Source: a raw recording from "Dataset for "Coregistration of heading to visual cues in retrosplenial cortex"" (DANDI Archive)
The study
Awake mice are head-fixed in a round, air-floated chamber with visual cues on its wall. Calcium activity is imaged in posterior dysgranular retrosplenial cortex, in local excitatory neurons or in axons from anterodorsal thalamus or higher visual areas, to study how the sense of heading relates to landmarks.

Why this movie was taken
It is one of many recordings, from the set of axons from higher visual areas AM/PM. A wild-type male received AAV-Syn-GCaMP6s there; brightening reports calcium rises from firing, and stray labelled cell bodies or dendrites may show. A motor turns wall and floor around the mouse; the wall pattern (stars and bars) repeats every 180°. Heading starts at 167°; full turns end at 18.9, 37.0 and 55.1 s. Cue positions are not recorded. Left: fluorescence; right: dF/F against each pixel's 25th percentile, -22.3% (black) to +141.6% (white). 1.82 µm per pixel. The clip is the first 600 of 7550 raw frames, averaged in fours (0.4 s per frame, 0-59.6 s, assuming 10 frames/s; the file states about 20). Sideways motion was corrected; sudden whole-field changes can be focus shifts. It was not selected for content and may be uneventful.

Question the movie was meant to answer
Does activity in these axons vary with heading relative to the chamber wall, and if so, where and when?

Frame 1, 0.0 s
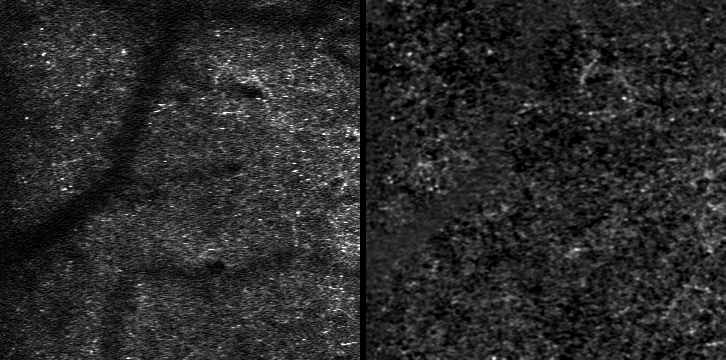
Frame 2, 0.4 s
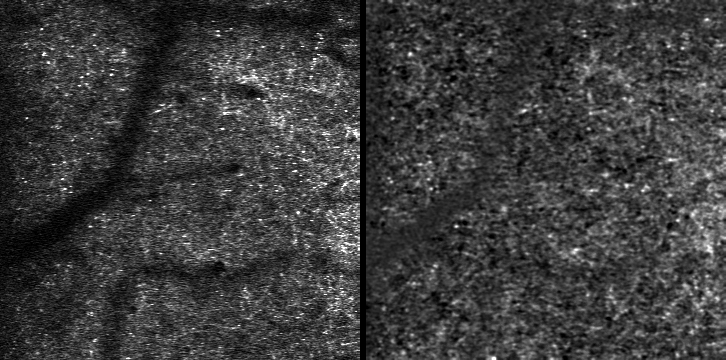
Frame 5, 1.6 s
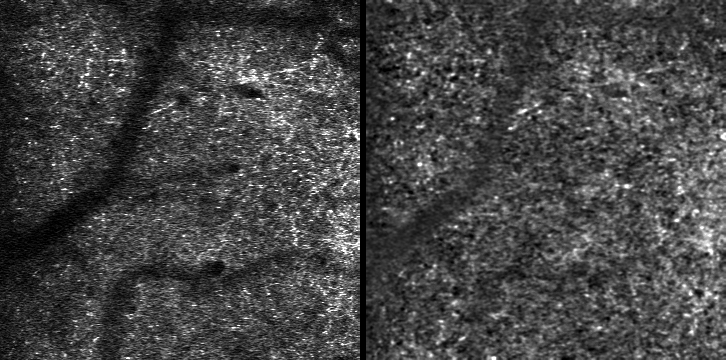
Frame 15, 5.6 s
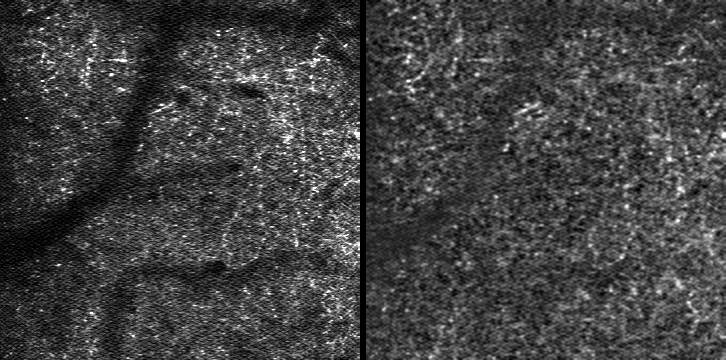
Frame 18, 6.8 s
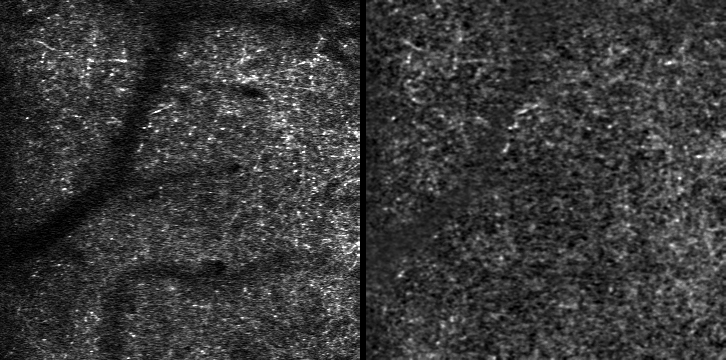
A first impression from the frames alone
Fibres with different preferred headings respond in a fixed order every half turn. In the frames and earlier notes, the beaded fibre peaks near 90/270 degrees on six passes, the puncta across the vessel near 40/220, and one far bouton near 145/325. The wall pattern repeats every 180 degrees, so visual drive predicts this (established). The order is preserved, and different fibres peak in different phases, which is harder to explain by one shared brightness or focus change. Inference: these axons report the current view rather than a unique heading. Cue positions are unknown, so preferences cannot be matched to stars or bars.

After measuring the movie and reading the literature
Visual axons follow the repeating wall pattern
As a chamber with a twice-repeating wall pattern turned around a mouse, about one in ten active spots on fibres from its higher visual areas brightened twice per turn, each at its own part of the pattern, which is the result the original study already reports.

Axons from higher visual areas AM/PM bring visual information to retrosplenial cortex. If the wall repeats every half turn, a view-driven axon should brighten twice per turn. The first reader saw this in three structures, in a fixed order. The observation holds; the view-based interpretation is supported, but its cause could not be tested here, because no lights-off, reversed-rotation, same-field single-cue or structural recording was available. The source paper already reports the result.

A beaded fibre peaks near 108/288 degrees, a punctum across the large vessel near 44/224 and a bouton near 147/327. Their order is kept in 6 of 6 half turns by phase, and in 5 of 6 by maximum. The half-turn cycle explains 55-78% of their variance, 1% in the vessel, 4% of whole-field brightness and 0.1% of residual sideways motion.

The pattern is wider than these picked spots. Of 918 spots chosen without using heading, 10.6% follow two cycles per turn and none follow nearby off-harmonic rates. Merging correlated spots leaves 62 of 464 groups, with phases over the whole half turn, which a shared brightness change or single focus oscillation would not give. Phases from the first half predict later passes, with weakening agreement (0.85, 0.69, 0.53).

All 3 other movies with the symmetric wall show it (12-21% of spots), though the four come from two mice and about two fields. The 2 movies without that note show 0/158 and 14/613 spots. They are weak controls, one being a poor field and one having uneven rotation.

Evidence against a stronger claim: stable phase between recordings of one field is clear in 5705/5704 (58 of 93 spots within 20 degrees) but weak in 5703/5702 (38 of 139), where the images also align poorly. Only the fibre among the reader's structures clearly repeats in 5704. Another 8.2% of spots follow once-per-turn change in this clip; none of 72 repeats in 5704, so I read it as slow drift.

Frame averaging, registration and the short excerpt cannot create a 9-second cycle locked to heading, but local background subtraction might invert a few spots, and about six half turns say nothing of long stability.

The paper designed paired cues for this purpose, and states that visual cortical axons are bimodal with lights on and lose tuning with lights off. V1 boutons tiling a landmark track are known, as are symmetric-environment retrosplenial cells. What is left is a small addition, the spread of phases within a field. I score it low because it is expected and essentially published.

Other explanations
1. Focus or brain movement locked to the motor (about 3%). For: depth was not recorded; similarity to the mean image carries 0.03-0.12 of its variance at this cycle across movies, highest in 5713 (0.121), which has no tuned spots. Against: 93/93 spots survive regression; a single axial oscillation would give two opposite phases.
2. Motor speed or locomotion twice per turn (about 4%). For: speed carries 0.187 in 5703 and 0.249 in 5711. Against: only 0.035 in 5705 and 0.008 in 5704, with similar tuning. Locomotion unavailable.
3. Unique-heading signal. For: 8.2% of 5705 spots at one cycle. Against: 0 of 72 such spots pass 0.3 in 5704 (R 0.08), and among half-turn spots the first-to-second harmonic amplitude ratio is 0.32; the residue was not tested, so a small unique-heading part is not excluded.
4. Chance from striking spots: excluded for the population by held-out passes, not for each named spot.
5. Odour or texture cues on wall or floor (about 2%): untested.
6. Local cells or dendrites instead of AM/PM axons: identity rests on the injection.
7. Processing: averaging four frames (0.4 s) and rigid registration cannot create a 9-s cycle locked to heading; I used the fluorescence panel with local background subtraction, not the dF/F panel. Local subtraction can invert a neighbour's signal, so a few opposite phases may be spurious. The excerpt (about 6 half turns) limits claims about long stability.

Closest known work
PMC10082791 (opened): the nearest; same data and same result, bimodal AM/PM axons under symmetric cues, plus darkness. Left as new: only the spread of phases within a field and its repeat in one field pair, not stated in the passages read.
PMC7064342 (opened): V1 bouton axons in retrosplenial cortex, landmark-anchored and tiling a virtual track; differs in area (V1), linear track, trained task, no 180-degree symmetry.
PMC9761682 (opened): rat retrosplenial cells with twofold or fourfold tuning matching environment symmetry; cells not axons, many persist in darkness.
PMC11399390 (opened): duplicating a cue card makes rat postrhinal and retrosplenial head-direction cells bidirectional; cells not visual axons.
PMC6055052 (abstract only): model of bidirectional retrosplenial cells and landmark updating.

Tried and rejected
The fibre near (165,108) was tried as the beaded fibre: its 180-degree fit is 0.17. One-cycle tuning in 5705 was rejected as heading coding: 0 of 72 above threshold in both recordings. The first-second-half R of 0.91 at 2.4 cycles in 5704 (12 spots) has a median phase error of 147 degrees, a steady offset expected from a wrong frequency. Cross-recording stability as a general claim was rejected: clear in 5705/5704, weak in 5703/5702. A check returned nothing and was rerun as a check. My first report said 5 of 5 movies repeat; the effect repeats in 3 of 5, and the other two are weak controls.

